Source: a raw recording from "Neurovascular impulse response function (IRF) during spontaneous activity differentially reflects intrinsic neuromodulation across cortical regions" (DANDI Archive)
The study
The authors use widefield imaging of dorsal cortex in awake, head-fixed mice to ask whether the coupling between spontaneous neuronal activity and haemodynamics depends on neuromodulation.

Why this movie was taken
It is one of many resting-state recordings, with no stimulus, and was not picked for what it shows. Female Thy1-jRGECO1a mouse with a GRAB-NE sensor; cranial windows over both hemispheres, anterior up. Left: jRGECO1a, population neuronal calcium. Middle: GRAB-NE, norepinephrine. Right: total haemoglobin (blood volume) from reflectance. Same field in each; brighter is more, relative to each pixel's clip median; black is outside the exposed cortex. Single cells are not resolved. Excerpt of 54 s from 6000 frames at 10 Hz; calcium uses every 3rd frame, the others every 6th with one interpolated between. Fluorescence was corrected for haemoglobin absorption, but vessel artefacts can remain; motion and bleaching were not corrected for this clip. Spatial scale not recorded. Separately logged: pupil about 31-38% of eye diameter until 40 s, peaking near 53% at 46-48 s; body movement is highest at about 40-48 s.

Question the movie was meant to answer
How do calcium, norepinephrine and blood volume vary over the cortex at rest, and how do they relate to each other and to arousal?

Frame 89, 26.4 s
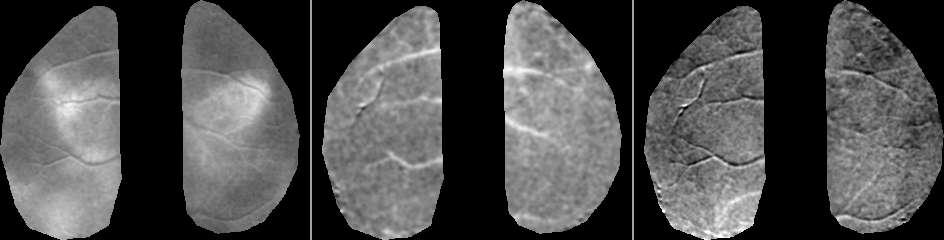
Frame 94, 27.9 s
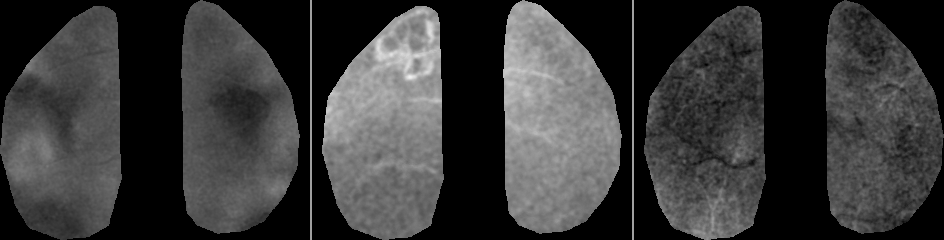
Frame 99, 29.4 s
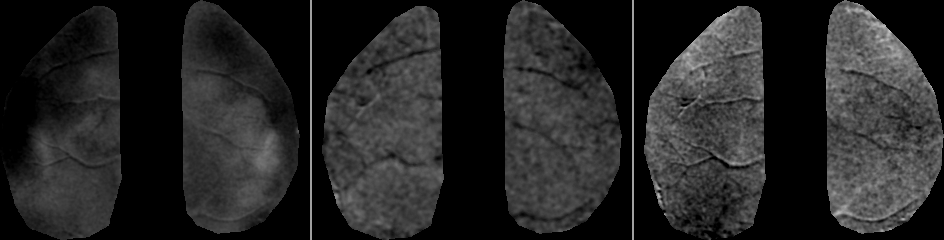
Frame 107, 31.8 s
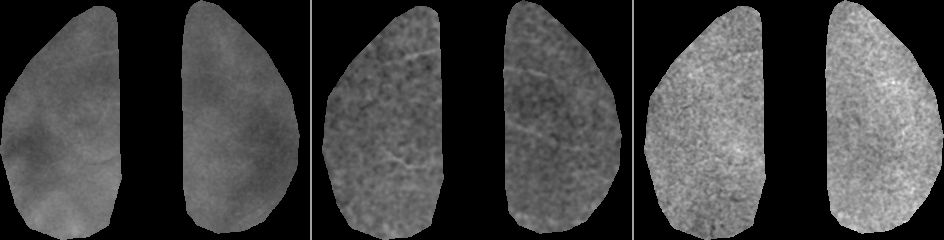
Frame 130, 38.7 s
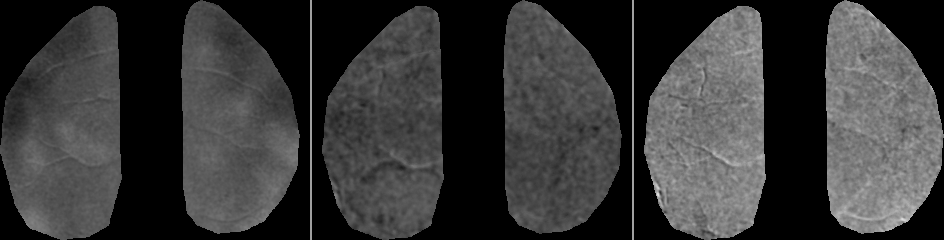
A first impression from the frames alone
A crescent at the patch border leads some bursts, outlasts the centre, and a crescent there is most silenced after the bout. Seen: at 26.1-26.4 s and about 40.2-40.5 s calcium is strongest along the lateral edge of the left medial patch. At 42.3, 44.7 and 47.7-48.3 s the centre has faded and a C-shaped rim stays active. At 50.7-51.0 s, still faintly at 52.2 s, a dark crescent appears at or just inside that border and is darker than the patch centre. The notes treat the rim as late recruitment or blood absorption at the centre. Absorption explains the late rim less well at 26.4 and 40.5 s, when blood volume shows no strong central focus, and explains the dark crescent poorly because blood volume shows no crescent at 50.7 s. Inference: a border population, perhaps the zone between limb and barrel cortex or one limb's representation, may have stronger recruitment and stronger after-suppression than the core.

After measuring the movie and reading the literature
Fixed C-shaped rim in one mouse's movement patch
In one hemisphere of one mouse, the C-shaped rim of a movement-linked patch of cortex was on average brighter than its middle in all three sustained bursts seen, but it did not lead them, and the dark crescent after one burst is a different, inner arc that is also relatively dark in most other dips.

Several needed tests were impossible (raw baseline fluorescence, HbO and HbR apart, sensory maps), and two came out unfavourable: a ring score is not unique to this spot or mouse, and a ring template did not transfer to the second run. The claim is therefore narrow: one hemisphere of one mouse, three sustained bursts.

The first reader saw a crescent at the edge of a movement-linked patch and proposed a border population that leads, outlasts and is then silenced. The crescent is real. During bursts at 26 s and 40-48 s calcium is highest along a C about 28 pixels from the patch centre, and the same pixels form a C in two bursts of another run. By one fixed threshold, mean rim exceeds core in 3 of 3 sustained events and 8 of 17 short ones. Blood volume repeats the rim-core difference 0.6-1.2 s later in both runs and both frame parities, which favours neuronal activity over simultaneous absorption error.

The rest of the story mostly fails. Lags are zero in 4 of 4 half-movies, and the core was ahead just before the 40.2 s crescent. Outlasting is a falling-phase bias in 3 of 3 bursts, gone within a second in main. The dark crescent lies at about 19 pixels, inside the bright C. The same arc is below the core-rim mean in 36 of 41 and 26 of 27 low frames, though below both in only 24 and 18. Modulation maps from main's negative and the other run's quiet frames agree at 0.91, other pairs less. The main post-bout dip is twice as steep as earlier ones, yet within 2 SD of the quiet fit, and dips after the other run's bursts are weak.

Could processing have made it? Median subtraction shifts each pixel by a constant, so it could add a static pattern but not the changing rim-core difference. Display clipping matters in a few frames that are not needed. Smoothing is far finer than the arcs. Blood-volume interpolation was excluded by parity. Excerpting is the real limit: 54 s windows hold very few bursts. Correction upstream could still colour late frames.

Seen: two arcs, repetition, zero lag, blood-volume following. Untested: why the inner arc modulates more (expression, optics or neurons), which body part, and whether other mice have it. The nearest opened result is movement recruitment beyond limb S1; I found no report of this ring, and could not read the source paper beyond its abstract.

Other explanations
1. One border population with strong recruitment AND special after-suppression (first reader): about 8%. For: 3 of 3 sustained bursts; steepest dip follows the main one. Against: different radii, zero lag in 4 of 4 half-movies, weak dips after 2 of 3 bursts.

2. Haemoglobin correction error as the whole cause: about 8%. For: Hb is focal over core and inner arc late (excess 0.2-0.33 uM at 167-172); GRAB inner excess correlates 0.37 with the calcium excess; zero-lag Hb correlation is positive (0.32, 0.23). Against: Hb adds nothing to inner excess (R2 0.05, 0.00 against 0.33, 0.47 for calcium); in a joint fit, rim-core calcium loads on Hb 1.2 s later (1.79, 2.39) and little on simultaneous Hb (0.19, 0.17); Hb difference is only 0.2-0.3 uM at 26.4 and 40.2 s. HbO/HbR not separable.

3. Uneven expression, baseline or window optics: about 40% for (a). The noise proxy is nearly flat (0.28-0.33) and does not settle it. It cannot alone give a rim-core difference that changes sign.

4. Chance edge shape of an irregular patch, C-like by selection: about 15%. For: displaced centres score as high or higher at 8 of 179 and 3 of 179 positions, best ones near ours, and other mice reach similar scores. Against: same pixels in two runs.

5. Brain motion or saturation: under 5%. Rings appear with little embossing (other-run 61-63) and at 2-7%, below the display ceiling.

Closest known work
Nearest opened: PMC10097678 (passages). Same: widefield calcium shows limb movement recruiting limb S1 plus adjacent motor cortex, while paw vibration did not recruit motor areas similarly. Differs: forelimb, passive stimulus, no ring or dip. Left as new: only a C-shaped rim in 3 spontaneous bursts in one hemisphere of one mouse, with a matching later blood-volume difference.

- PMC9243138 (opened, passages): dysgranular surround of barrel cortex has different inputs. Same: distinct surround. Differs: whisker area, electrophysiology, no bouts.
- PMC11177117 (opened, passages): very similar two-fluorophore, two-reflectance system with HbO/HbR-based correction. Differs: no rim in passages read.
- PMC12119086 (opened, passages): haemodynamic occlusion is spatially heterogeneous and can match sensor signals. Same: warns of an alternative cause. Differs: no ring.
- PMC6181368 (opened, passages): Thy1-jRGECO1a expression varies by line, region and layer. Same indicator family. Differs: no gain map.
- PMC7026117 (not opened; abstract): spontaneous VSD motifs in limb and barrel areas; sub-area rim not mentioned in the abstract.

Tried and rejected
- Otsu distance bands blurred the rim by including an anterior blob.
- Ring-minus-core template did not beat shifted templates in the other run (r 0.12; 18% as good).
- Displaced-centre ring score: high here (1.24, 1.43) but not unique, and other mice reach up to 1.88; it does not separate this C from other irregular activity edges.
- 'After-suppression' in the other run: inner excess -0.70 and -0.33 after its two bursts, the first about 2.7 s later.
- Fixed gain alone for the bright rim: rejected, because rim-core changes sign.
- Quiet gain maps of other mice are not C-shaped; other6 quiet and active maps anticorrelate (-0.43), so 'gain' there mixes areas.
- Inner-arc calcium excess is followed weakly by Hb in main (0.30 at 0.6 s) and not in the other run (about 0): no haemodynamic support for a neuronal inner arc.

